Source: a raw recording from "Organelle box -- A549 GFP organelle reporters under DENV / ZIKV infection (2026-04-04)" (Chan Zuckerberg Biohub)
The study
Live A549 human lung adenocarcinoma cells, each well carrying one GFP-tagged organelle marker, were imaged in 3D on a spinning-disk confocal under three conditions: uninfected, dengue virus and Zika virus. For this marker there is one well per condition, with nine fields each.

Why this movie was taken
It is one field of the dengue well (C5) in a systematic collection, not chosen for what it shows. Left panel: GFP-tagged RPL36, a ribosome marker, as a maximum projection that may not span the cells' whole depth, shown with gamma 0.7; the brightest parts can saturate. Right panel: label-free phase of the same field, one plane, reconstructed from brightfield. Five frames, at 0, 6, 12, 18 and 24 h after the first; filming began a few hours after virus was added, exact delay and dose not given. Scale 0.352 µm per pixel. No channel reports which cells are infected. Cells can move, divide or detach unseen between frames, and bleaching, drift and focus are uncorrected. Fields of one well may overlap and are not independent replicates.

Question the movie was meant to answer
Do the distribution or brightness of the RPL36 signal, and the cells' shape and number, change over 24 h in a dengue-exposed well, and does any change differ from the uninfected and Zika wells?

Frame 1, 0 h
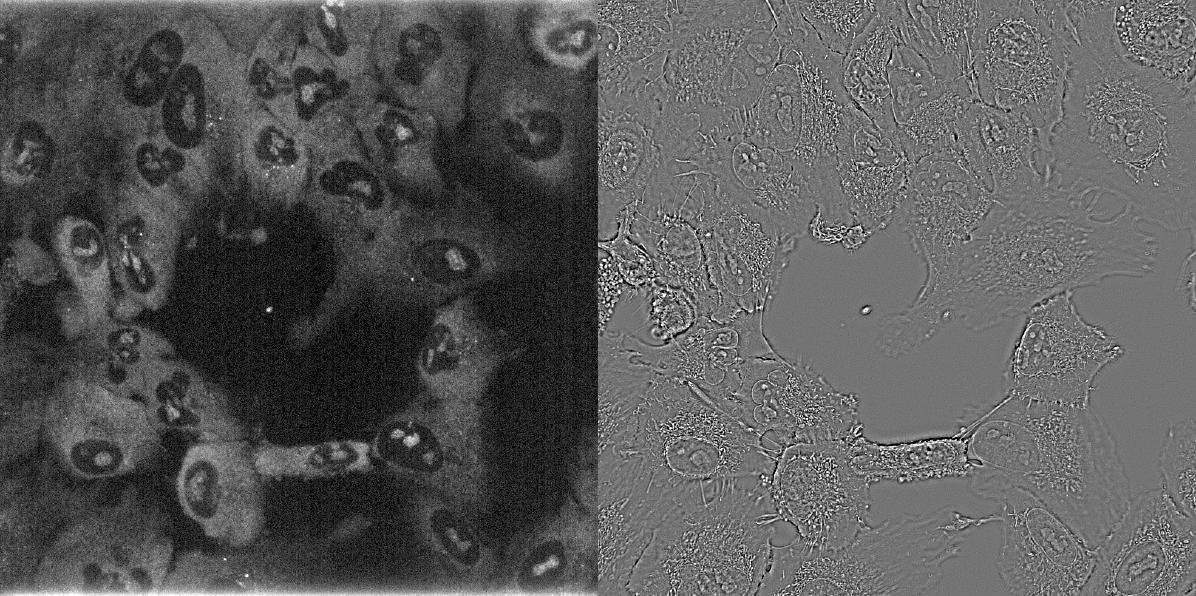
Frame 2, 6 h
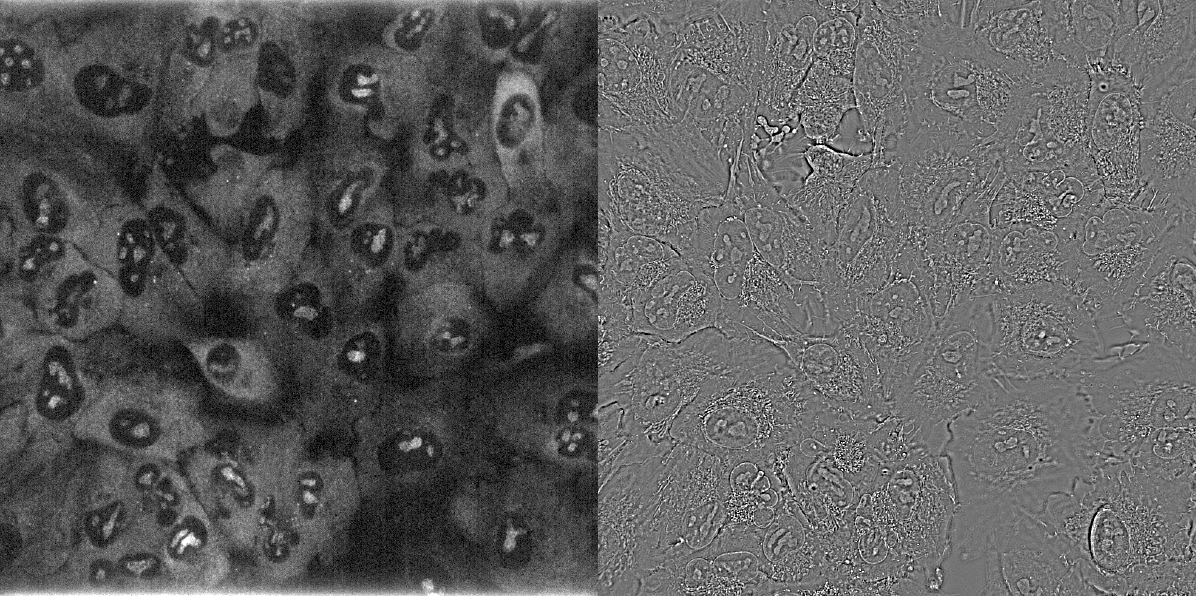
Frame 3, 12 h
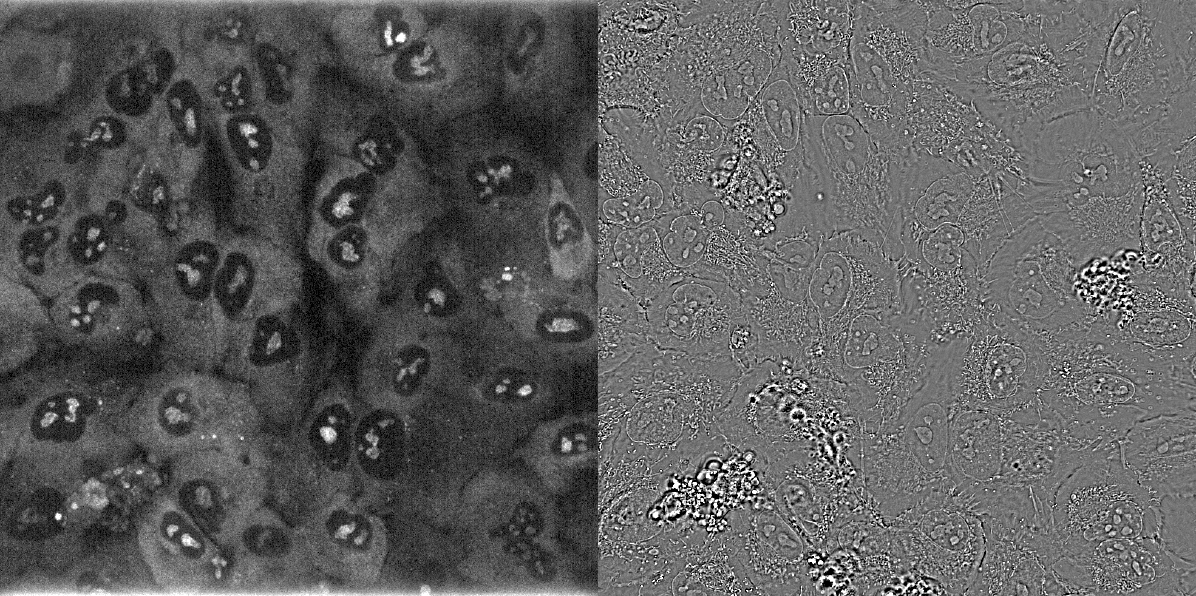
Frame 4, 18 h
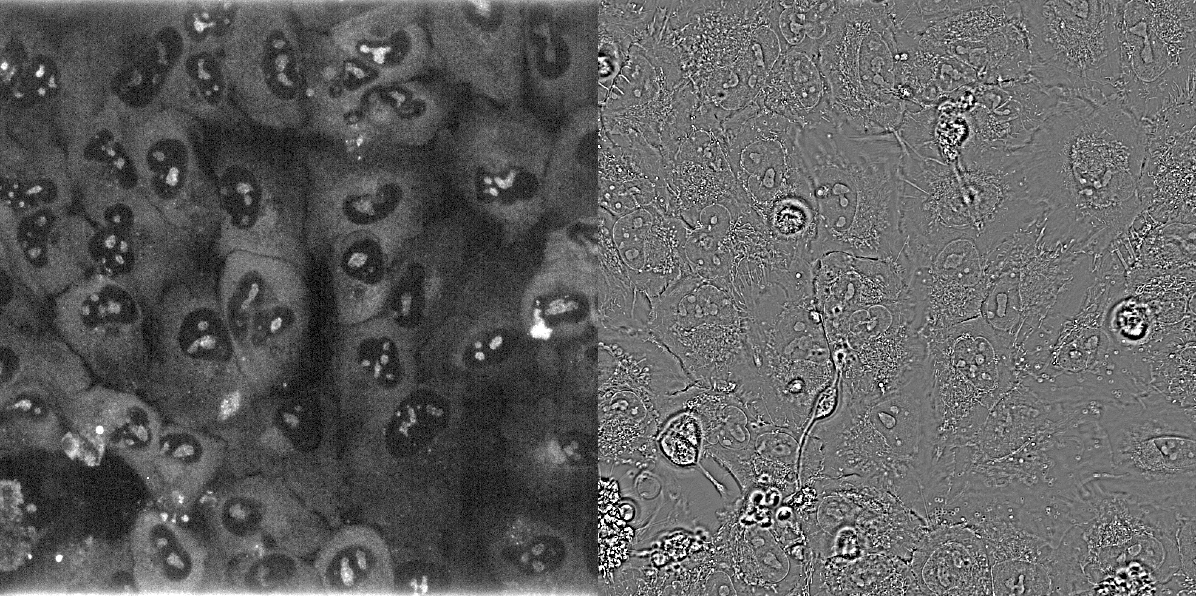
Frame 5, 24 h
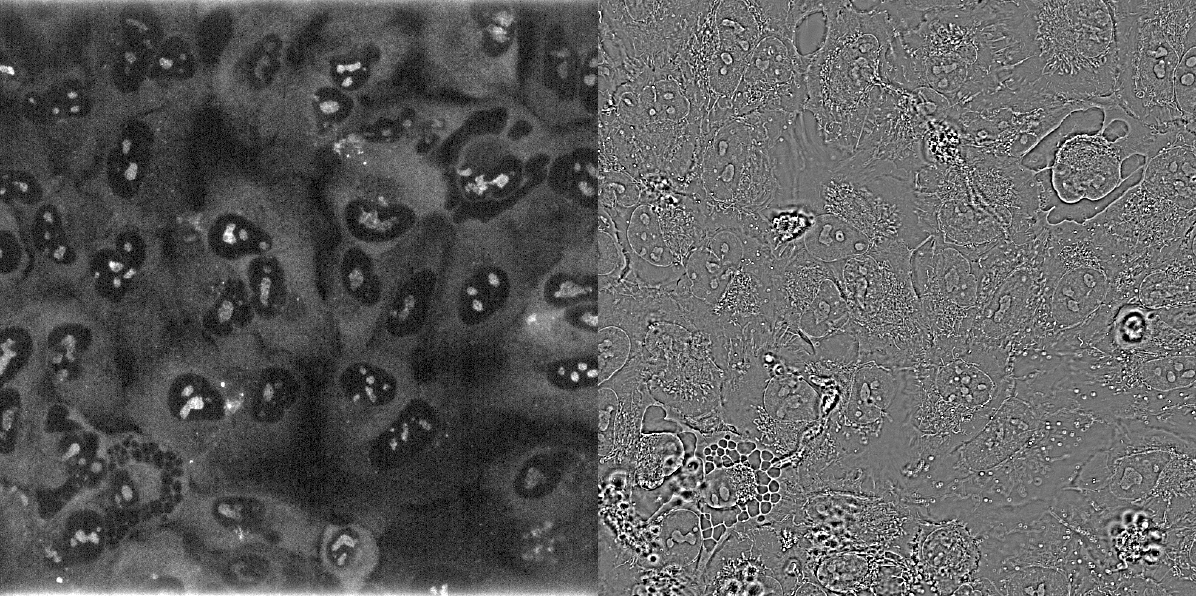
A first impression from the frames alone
A cell that stayed in place as a flat cell for at least 6 h ends up rounded inside a ring of crescent-shaped spaces, with intact and brighter nucleoli. Seen: at 12 and 18 h a flat cell with one large irregular nucleolus and smaller ones beside it sits in nearly the same place. At 24 h a rounded body with a similar nucleolar group lies there, surrounded by smooth-walled spaces as dark as bare substrate, with cytoplasm-like signal outside them. Its nucleoli look brighter and more compact than at 12 h. Inference: ordinary apoptotic shrinkage should break up the nucleus, but here the nucleus and nucleoli survive. Candidates are partial enclosure by a neighbour (entosis-like), retraction from neighbours that stay joined around it, or peripheral giant vacuoles. Tracing the cell back through nucleolar pattern makes a floating cell that settled there less likely.

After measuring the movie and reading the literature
A cell partly ringed by clear crescent-shaped chambers
At the last time point of one dengue-exposed field, a compact cell with an unbroken nucleus is almost surrounded by smooth-walled clear chambers (gap in 22 of 24 directions), but the images cannot tell whether the chambers are inside the cell or are spaces between cells, nor whether the virus caused them.

What cannot be settled comes first. Telling a vacuole from a space between cells needs a z-stack with membrane and external fluid dyes, and linking it to dengue needs an infection marker and more wells. None of these is available here.

What is seen is one cell at one time point. At 24 h a granular body about 23 µm across, with an unfragmented nucleus and bright nucleoli, is flanked by four smooth-walled chambers that agree in RPL36 and phase. A dark gap is present in 22 of 24 directions; in the other two the body and outer cytoplasm look joined. The chambers (mostly 39-45) match the cell's own nucleoplasm (42) and a cell-free hole at 18 h (36-46). At 18 h a spread-out cell lay there with no chambers.

The first account needs trimming. The ring is not closed. The nucleoli brightened mainly from 12 to 18 h, before rounding (114, 164, 183), and their bright area grew, so 'more compact' fails. The nucleolar pattern links 12 to 18 h, but from 18 to 24 h this place is not among the six best matches in the field. Same cell is inferred from position.

Four chambered cells were found at 24 h: two here and two in ZIKV_2. None was seen in two other dengue fields or two uninfected fields, the search being mostly by eye. Two of the four stand where there was an open gap at 18 h, which counts against vacuoles. Uninfected fields also have smooth holes, and small gaps beside one granular cell. Looser automatic counts found void-like patches in every condition. A virus link is therefore only a hint.

Peripheral vacuoles (about 45%) and retraction or left-over gaps (about 43%) are nearly level. Septa, a small round chamber, honeycomb-vacuole cells in three of four virus-exposed fields, and an unrounded chambered cell in ZIKV_2 favour vacuoles. Open-hole darkness, the sharp rim of the body, and the earlier gaps favour retraction. Entosis is unlikely. The max projection cannot create the dark chambers, which phase shows in a single plane, but overlap in it could fake the join and the septa, and 6 h spacing hides how they formed.

The record has no paper and does not mention this. The nearest paper opened reports vacuolization with paraptosis-like features in Zika-infected myoblasts (PMC7508361); rounding is known in Zika-infected A549 (PMC9431523), and merged vacuoles with whole nuclei in methuosis (PMC4329815). Only the ring arrangement in one dengue-exposed A549 cell was not found in print.

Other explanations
1. Retraction with surviving tethers, or a left-over gap being closed by neighbours: about 43%. For: sharp phase rim of the body; open-hole darkness; gaps at 18 h at 2 of 4 sites; smooth intercellular holes, and small gaps beside a granular cell, in uninfected fields. Against: septa, small round chamber, no gap at this cell's site at 18 h, and an unrounded chambered cell in ZIKV_2. 2. Entosis or partial enclosure: about 6%. For: a round body within cytoplasm-like signal. Against: several chambers, a join with the sheet, no outer-cell nucleus seen pushed against a chamber. 3. A different cell moved in: about 4%. For: nucleolar match not unique. Against: near-identical position, similar nucleolar group. 4. Artefact: about 2%. The walls appear in two independent contrasts. Max projection cannot make a dark chamber where signal exists within the projected depth, and phase is one plane; but the projection can overlay the body on a sheet, so the apparent join, septa and enclosure in RPL36 could be overlap, and signal outside its depth would be missed.

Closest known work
Nearest opened: PMC7508361 (passages read): Zika-infected human myoblasts show strong vacuolization and a caspase-independent, paraptosis-like effect without TUNEL signal. Same: flavivirus, clear vacuoles, no apoptotic nucleus. Differs: cell type, virus, EM evidence of endoplasmic reticulum change, no ring of chambers in passages read. It cites Monel et al. 2017 (PMC5470047), which I could not open. PMC9431523 (passages read): Zika-infected A549 lose impedance from about 24 h with more cell rounding; no vacuoles matched. PMC4329815 (passages read): methuosis, vacuoles that merge, nuclei unfragmented; not infection. PMC11542918 (passages read): one giant vacuole in detached cells, distinct from entosis; here chambers are several and the cell is attached. PMC7810754 (passages read): dying cell detaching from neighbours on non-adhesive patches, near the retraction rival. PMC9640912 (opened, no matches): live ER reporter in dengue infection. Not opened, abstracts only: PMC9555206 (Zika vacuoles in neural progenitors), PMC4018392 (tick-borne encephalitis virus, vacuolization in Caco-2 monolayers). Left as new: only the ring arrangement in a dengue-exposed A549 culture, one cell.

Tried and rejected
Phase correlation gave zero or one pixel shift for later pairs with about 95% error (a spurious 107 px for the first), so it is uninformative. Template matching did not single out this cell between 18 and 24 h. A strict void finder hit DENV_2 (3) and ZIKV_2 (4) at 24 h plus ZIKV_2 at 18 h (1), none in 10 uninfected frames, but caught only one of this cell's four chambers, so its blanks are weak. Two looser settings recovered all four chambers (as five regions) but went against a clean virus difference: at 24 h, 15 or 12 in DENV_2, 10 or 6 in ZIKV_2, 7 or 7 in DENV_5, 4 or 4 in DENV_4, against 4 or 4 and 2 or 3 in uninfected; the looser one also gave 8 in DENV_5 at 0 h and 8 in ZIKV_2 at 6 h. Many hits are other smooth patches. Outer-sheet brightness (87-93) did not reveal its owner: the subject at 18 h reads 68-100, the right neighbour 51-89 at 24 h.

